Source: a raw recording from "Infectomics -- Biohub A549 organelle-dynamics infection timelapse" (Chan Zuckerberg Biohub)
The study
Live A549 human lung adenocarcinoma cells carrying fluorescent reporters are imaged over time on Mantis, a combined label-free and light-sheet microscope, in three conditions: uninfected, dengue virus (MOI 5) and Zika virus (MOI 5), one well and 81 fields each for this marker.

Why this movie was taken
It is one field of the dengue well, from a collection pairing label-free images with fluorescence during infection; it was not chosen for what it shows. Left panel: green is CAAX-mScarlet (plasma membrane), magenta is H2B-IFP (nucleus). Right panel: label-free phase of the same field, one plane. No channel reports which cells are infected. There are 11 frames, 120 min apart, from 5 h to 25 h after infection (taking the archive's 'hours post perturbation' as the first frame), at 0.260 µm per pixel. Fluorescence is a projection that may not span the cells' whole depth, shown at gamma 0.7 with fixed contrast; the brightest parts can saturate. Bleaching, drift and focus are not corrected. Fields of one well can overlap, so they are not independent replicates.

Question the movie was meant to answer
No specific question is stated; what, if anything, changes in the cells' membranes, nuclei, shape, number and phase appearance over this period in the dengue-exposed well?

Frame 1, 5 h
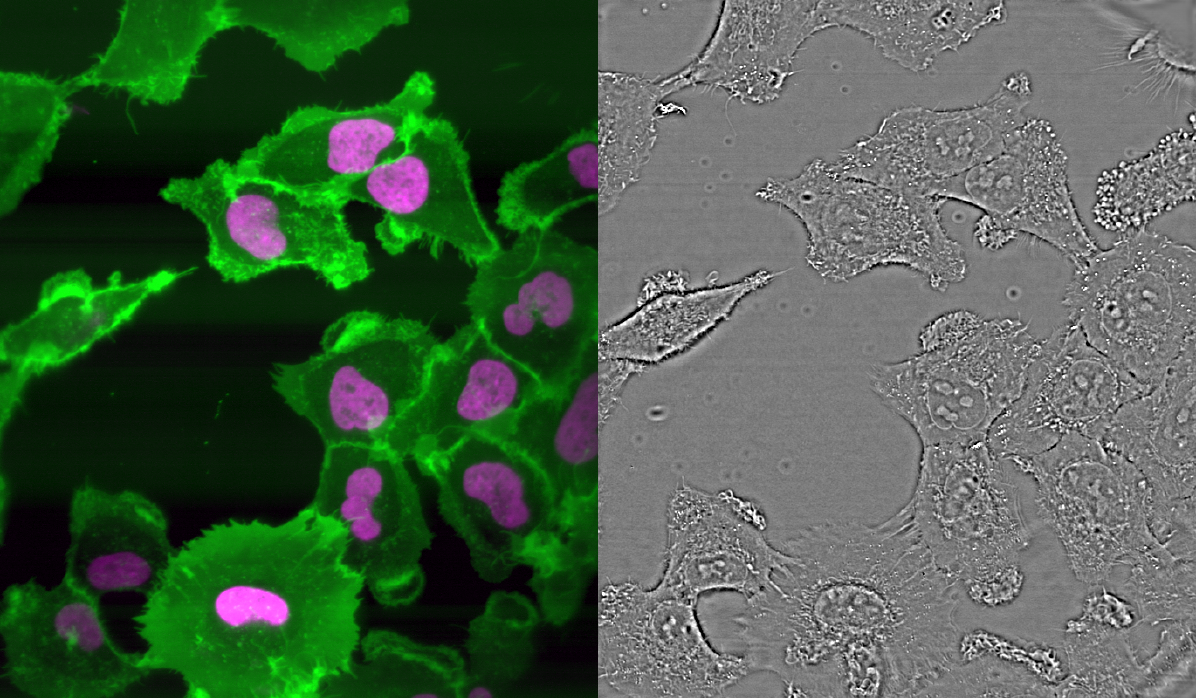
These are A549 cells, an epithelial line from a human lung adenocarcinoma that grows as motile, loosely joined islands. The CAAX tag is lipidated and anchors mScarlet to the inner face of the plasma membrane, and H2B-IFP is built into chromatin. From other work, dengue virus enters by endocytosis, fuses from acidified endosomes, and is translated and replicated on remodelled ER, with new virions usually leaving from roughly half a day onward. The movie asks whether that hidden programme alters cell shape, nuclei, survival or division. With no infection reporter, no individual cell can be called infected.

At 5 h the cells look viable and active. They adhere in islands around bare substrate, and CAAX is enriched at cell–cell contacts, ruffles and fine spiky protrusions, while one broad cell is spread flat with a fringed margin. The nuclei with H2B signal are in interphase, with gaps in the chromatin matching nucleoli seen in phase. Several are lobed, which is common in this aneuploid line and probably not viral. Some cells, including the elongated one, show little or no H2B, so reporter expression is probably uneven. Phase granules, dense in one cell at the field's edge, are probably vesicles or lipid droplets. There is no obvious cytopathic damage, as expected this early.

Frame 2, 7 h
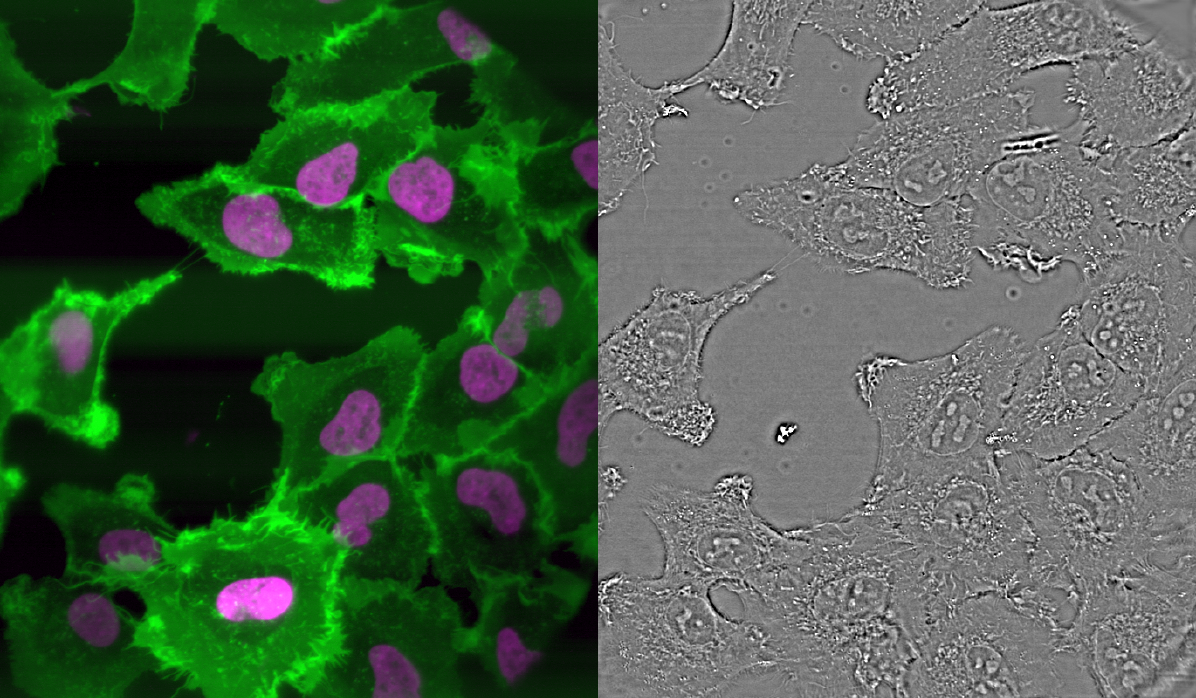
The cells are still spreading, migrating and making contacts, with no sign yet of viral damage. In the upper island, neighbours have closed most of the notch between them, and CAAX now lines a fuller shared border. The cell below facing bare substrate has replaced a folded ruffle with a broad, thin lamella and a small ruffling corner, as expected of actin-driven protrusion. The elongated cell has become broader and angular, and fine membrane threads now run from its tip to the island; these could be filopodia or retraction fibres. The fringed cell is slightly less spread, with brighter edges.

More nuclei are in view, mainly near the margins, so cells probably moved in. No mitotic figure is visible, though a division could fit between frames. The elongated cell now shows a hazy H2B nucleus, so, if it is the same cell, its earlier weak signal probably reflected depth coverage rather than absent expression. Nucleoli remain distinct. Dengue may be replicating on the ER, but this ordinary motility cannot show it.

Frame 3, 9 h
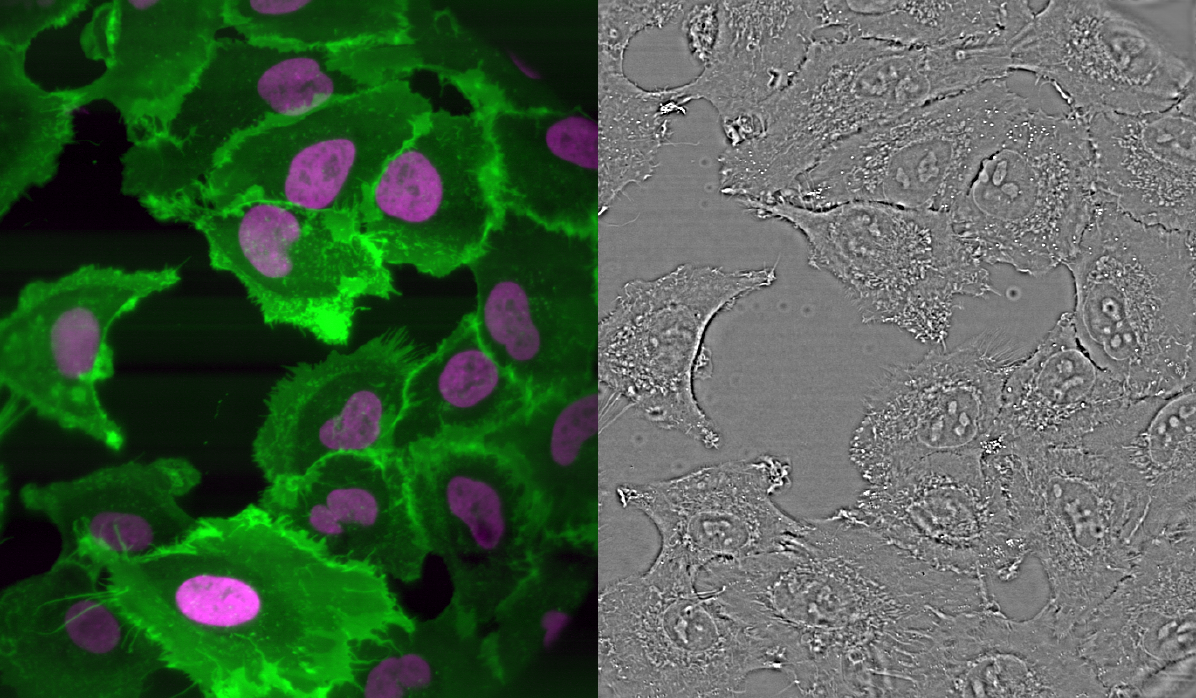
The islands are advancing into the bare substrate while individual cells reverse or redirect their protrusions, so active motility still dominates. At the upper island, one cell has withdrawn its pointed arm and pushed a dense, ruffled CAAX front into the gap, while the cells above it spread outward over nearby free surface. The threads to the elongated cell have gone. That cell now has a smooth concave edge between two pointed ends, probably contractile actin cables pulling between anchored adhesions. Facing it, the former lamella has become a rounded, spiky margin.

The fringed cell has re-spread and elongated, reversing its slight retraction, and its notched nucleus is now a smooth oval, probably because cytoskeletal tension on it has changed. Long membrane threads still lie across its neighbours. Nuclei remain in interphase with clear nucleoli, and no rounding, fragmentation or mitosis is visible. Any dengue replication has not visibly impaired adhesion or movement.

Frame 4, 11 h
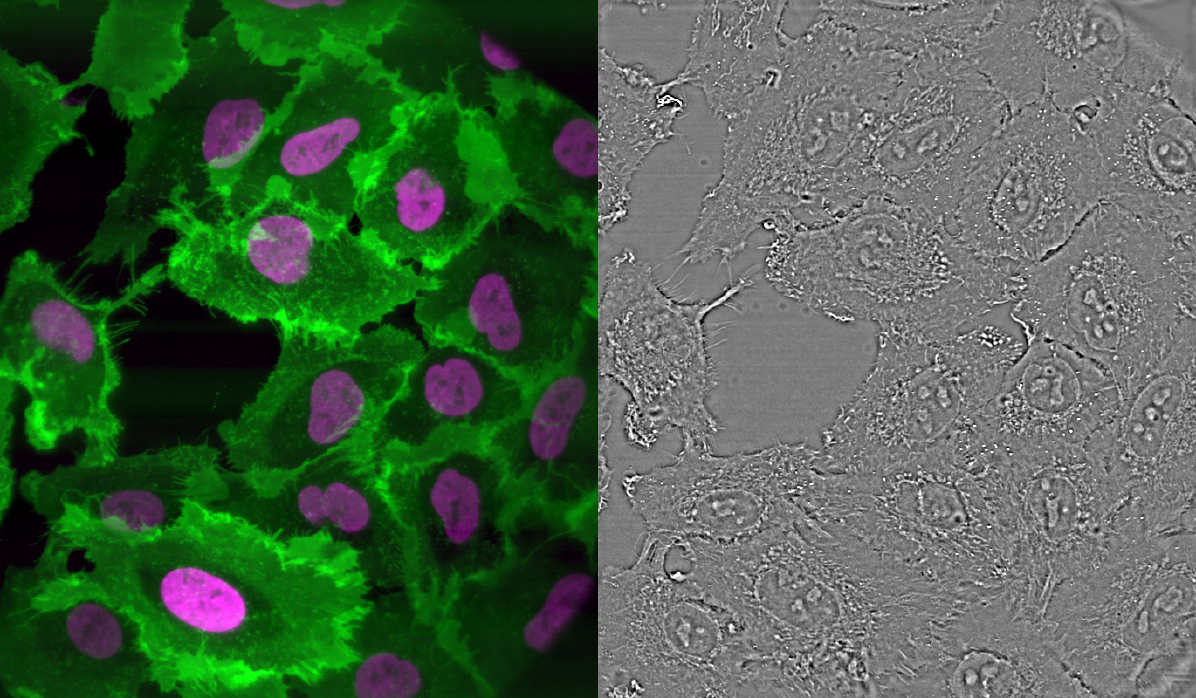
The cells are closing the bare gap from its rim, and islands that faced each other at 9 h have joined. The upper-island cell has withdrawn its dense ruffled front and spread sideways, while the rounded, spiky cell below has extended up to meet it, with bright CAAX at the junction. Below the gap, another cell has spread thinly to reach that same neighbour. The elongated cell has filled in its concave edge, so the tension spanning its two ends has probably been overcome by protrusion. It now carries fine spikes, and its slender arm reaches the upper cell; these could be filopodia or retraction fibres.

CAAX patches cover parts of several nuclei, probably where neighbours' lamellae overlap or a ruffle lies above. The fringed cell has pulled back on one side but keeps its smooth nucleus. All visible nuclei remain in interphase with clear nucleoli, one still deeply bilobed, and no cell is rounding up or dying. Contact formation and motility continue despite dengue exposure.

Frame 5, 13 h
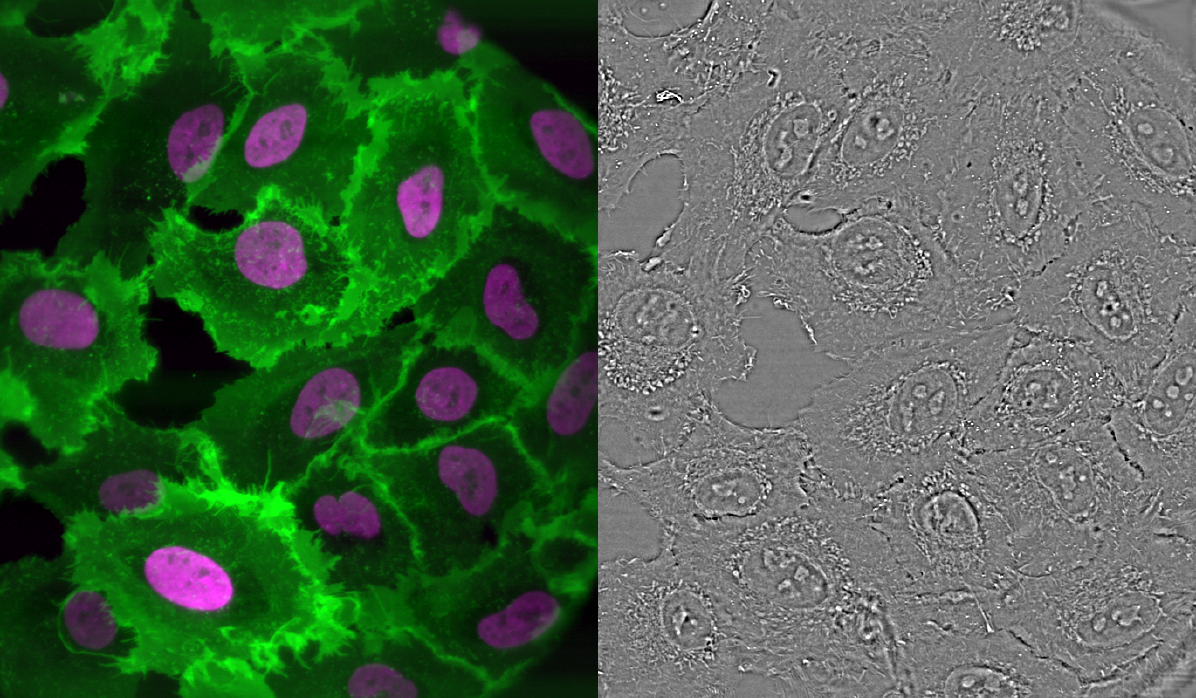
The cells are converting loose, spiky fronts into broad sheets, and the bare gap has shrunk to a small irregular hole. The elongated cell has changed most: its slender arm and fine spikes have given way to a wide lamella that meets the upper cell along a shared edge. Its nucleus now covers a larger, oval area, probably because actin tension flattens it as the cell spreads. Among cells away from the gap, CAAX marks longer, straighter borders, consistent with maturing contacts. Closure is not uniform, since a small opening has appeared behind the upper-island cell.

The fringed cell has drawn in on one side, and its feathered margin overlies parts of two neighbouring nuclei, supporting the overlap explanation. Granules ring several nuclei in phase; these are probably vesicles or lipid droplets gathered in the thick central cytoplasm, and cannot be read as dengue replication sites. Visible nuclei remain in interphase, without clear cytopathic damage.

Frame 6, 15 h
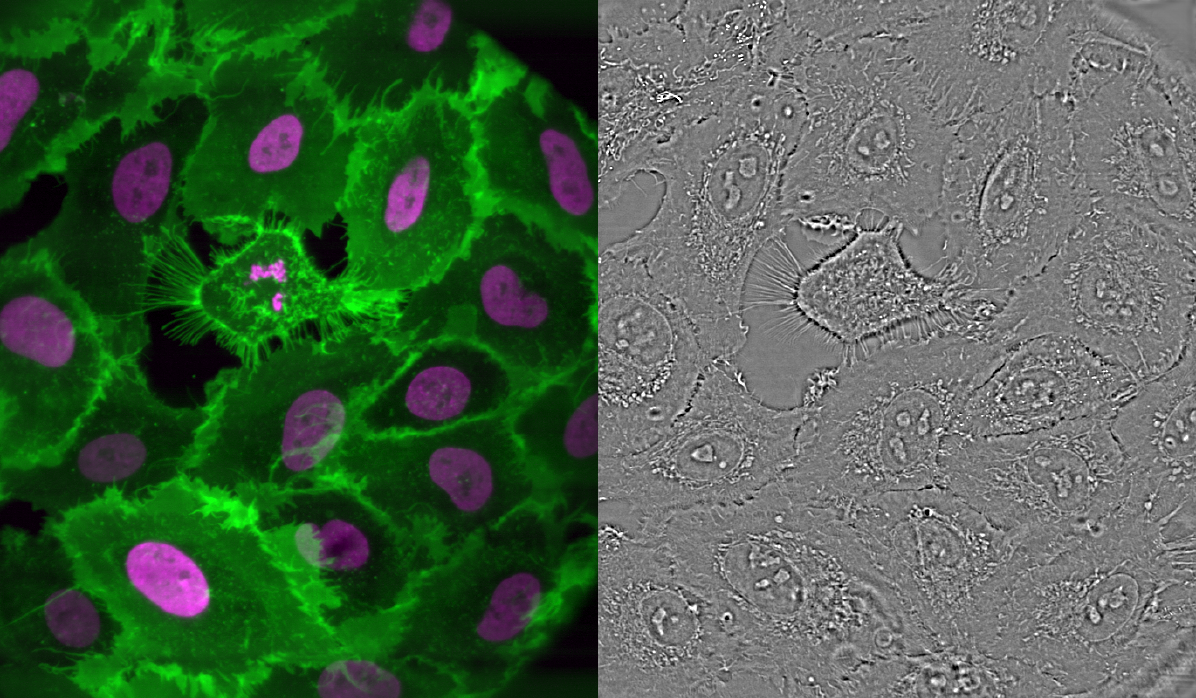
The upper-island cell has entered mitosis, the first clear division in this field. Its flat nucleus and nucleoli have been replaced by compact, irregular H2B masses, as expected when chromosomes condense and the nuclear envelope breaks down. The cell has drawn in from a broad sheet, leaving radiating CAAX-lined retraction fibres that probably mark its former adhesions. Its short membrane folds and spikes may store surface as it contracts.

The chromatin forms one larger and one smaller clump, which fits prometaphase with chromosomes not yet aligned better than symmetrical anaphase. A multipolar or faulty spindle, or incomplete depth coverage, could also explain it. Apoptosis is less likely, with no blebbing visible.

This withdrawal reopens substrate around the cell, while neighbours keep spreading elsewhere. The fringed cell's sheet now covers one lobe of its neighbour's notched nucleus. Division shows that at least this cell, whether infected or not, can still enter mitosis.

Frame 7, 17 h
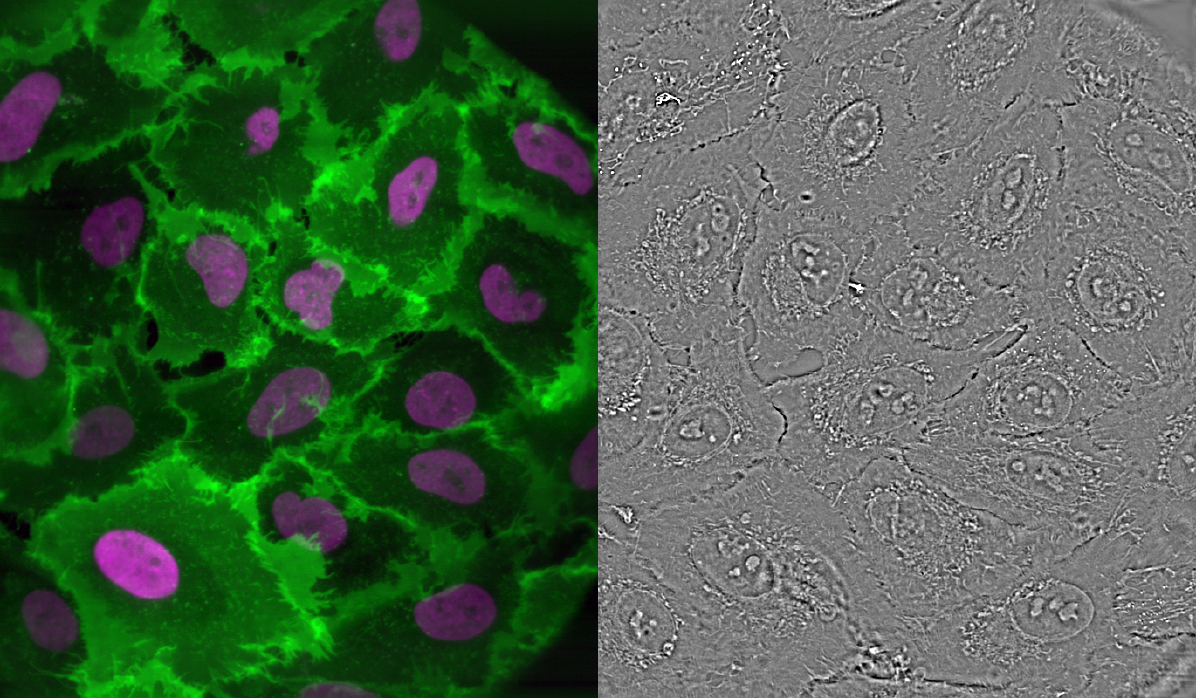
The mitotic cell has completed division, and its two daughters have re-spread into the space it vacated. Two H2B nuclei of broadly similar size now lie where the condensed masses were, separated by CAAX-lined borders. Their chromatin has decondensed, leaving some bright spots, and nucleoli have re-formed in phase, so anaphase, cytokinesis and nuclear reassembly all fell between frames. This outcome argues against a grossly multipolar division, although the lobed daughter nuclei could reflect lagging chromosomes, uneven envelope reassembly or simple squeezing during spreading.

The retraction fibres are gone, probably reused as tracks and anchors for re-spreading, and the daughters and their neighbours have reduced the bare gap to slivers. Just above, one cell's H2B area has become small and pinched; phase shows a larger nuclear outline, so partial depth coverage is as likely as real shrinkage. The fringed cell's sheet has slid off its neighbour's lobe onto the nucleus's lower edge, again supporting overlap. Division and spreading remain intact here, but the daughters' infection status is unknown.

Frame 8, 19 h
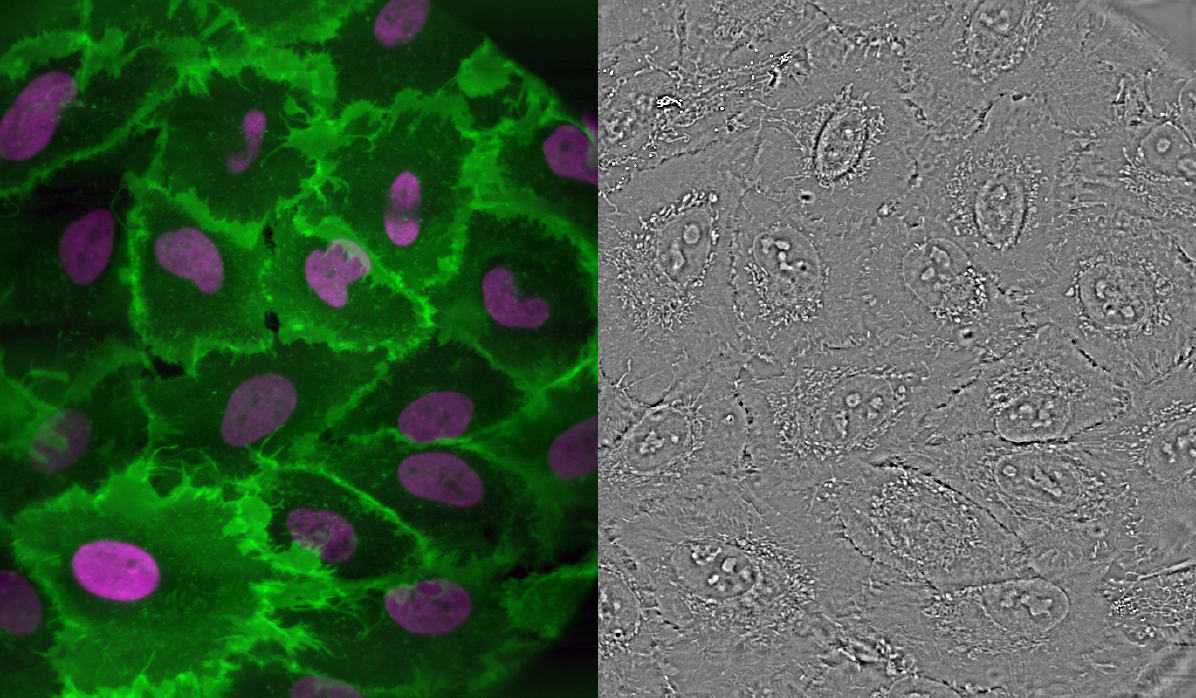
The daughter cells are settling into the sheet as separate neighbours. Their nuclei have moved further apart, from about 26 to 38 µm, and CAAX now outlines two broad cells with only small openings between and below them. One daughter's nucleus is still notched two hours on. In phase its indented side faces a compact cluster of granules, as it did at 17 h, so organelles gathered beside the nucleus, perhaps around the centrosome and Golgi, are probably indenting it. A mitotic error is neither needed nor excluded.

The fringed cell has drawn back part of its upper margin, leaving long, curved membrane threads, probably retraction fibres, while its opposite side spreads in feathered lobes. The bilobed nucleus beside it has become more compact, with patchy H2B, and phase granules now obscure its outline. The cell may be thickening, leaving its nucleus only partly sampled; early chromatin condensation or damage is possible but not established.

The pinched H2B nucleus is now a thin, curved strip inside a much larger phase outline, favouring partial depth coverage over true shrinkage. No cell is clearly dying, and dengue-specific damage is not evident.

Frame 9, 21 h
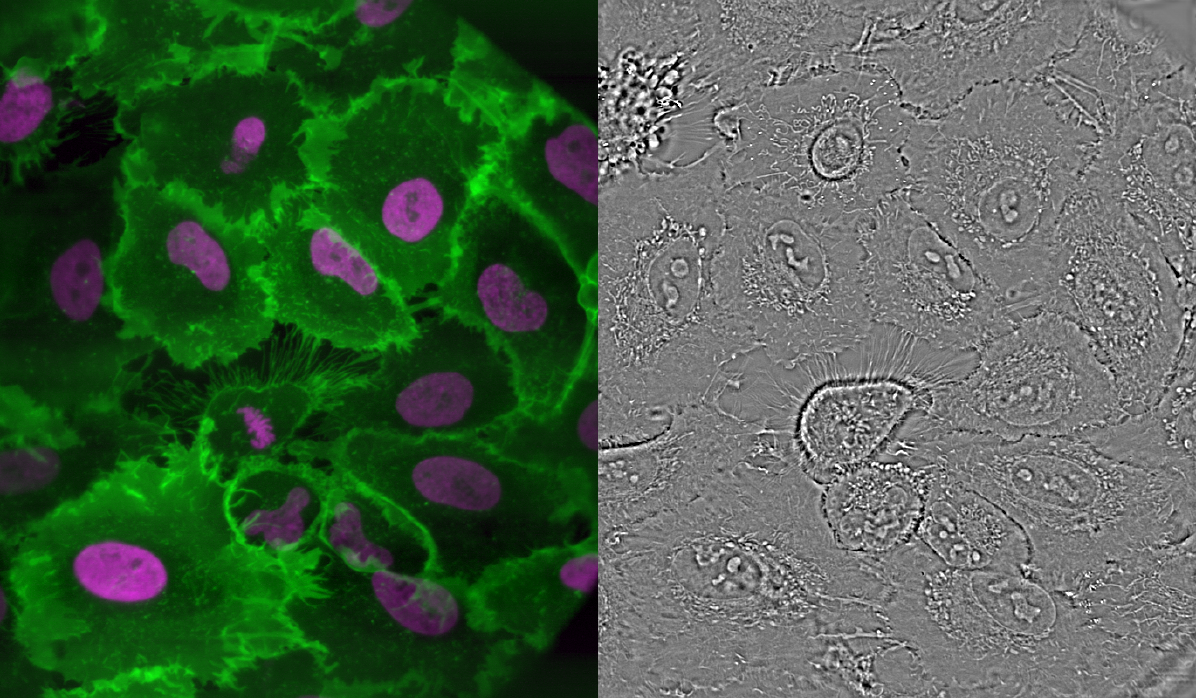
Two more cells have gone into division, and one has probably already finished, so the cell cycle is still running in this dengue-exposed sheet. The cell below the earlier daughters has rounded up, and its oval nucleus has become a narrow, slightly ragged H2B bar, as expected of a metaphase or late prometaphase plate seen edge-on. It stays tethered by a fan of CAAX-lined retraction fibres across the substrate it vacated, and its thick edge stands out in phase.

Next to the fringed cell, the bilobed cell has been replaced by two compact cells with a CAAX-lined border between them. They are probably its new daughters, so its patchy H2B at 19 h was probably prophase condensation rather than damage. Both nuclei are lobed. At least one already has distinct round nucleoli and curves around a cluster of granules, so indentation by crowded organelles in a small cell is more likely there than unfinished reassembly.

The older daughter's notch has largely smoothed, weakening the mitotic-error idea. At the upper edge, one cell has contracted into a coarsely granular mass, leaving spiky fibres, but its H2B nucleus is not fragmented. Stress, early death or viral damage are possible; infection is unproven.

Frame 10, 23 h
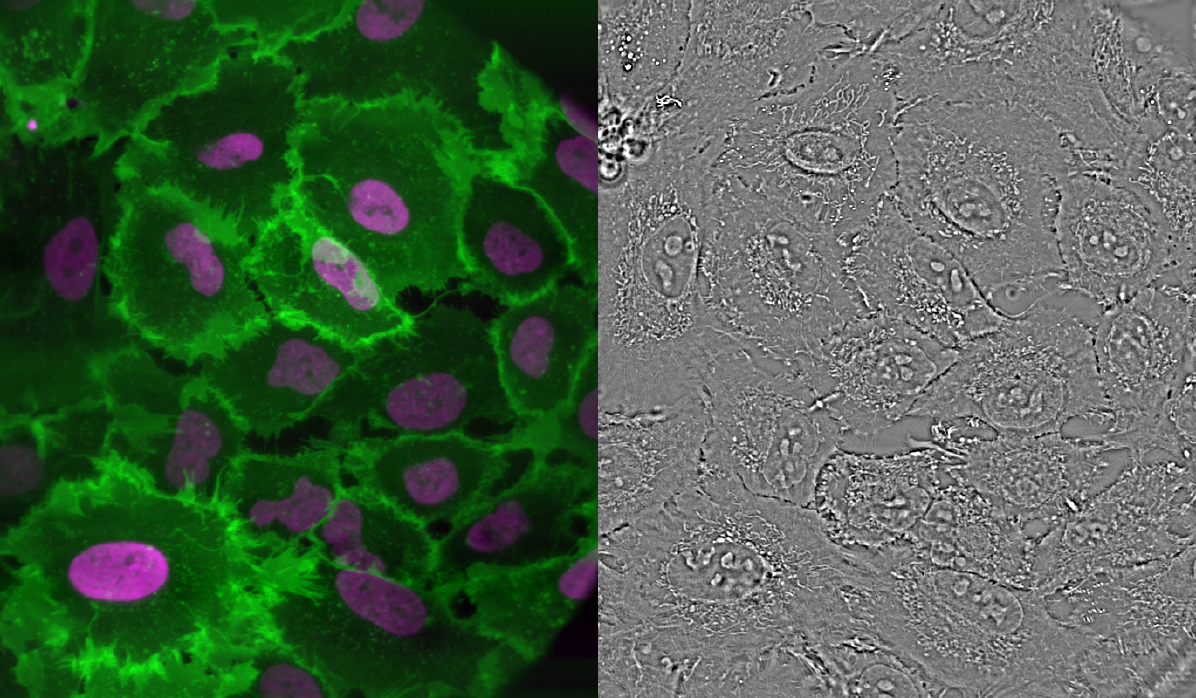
Proliferation now dominates the sheet, although one cell has probably died. The metaphase cell has finished dividing: its plate and retraction fibres are gone, and two re-spread cells with separate nuclei and re-formed nucleoli occupy the space. Two more divisions probably fell between frames. The deeply notched nucleus on the far side has been replaced by two smaller nuclei in separate CAAX-lined cells, and the large oval nucleus near the compact daughters by two of about half its area, though migration could contribute. The compact daughters keep lobed nuclei; organelle crowding, squeezing or a segregation error remains possible.

The contracted cell at the upper edge has lost its intact nucleus, leaving a bright H2B speck and a cluster of rounded bodies. This fits apoptotic collapse or detachment, and neighbours' membranes now cover part of its former space. One death cannot be attributed to dengue. At the far margin, part of another cell now contains small round bodies, about 1 µm across, that are darker than the cytoplasm in phase. They are probably early fluid-filled vacuoles. The pinched nucleus again fills most of its phase outline, further supporting partial depth coverage.

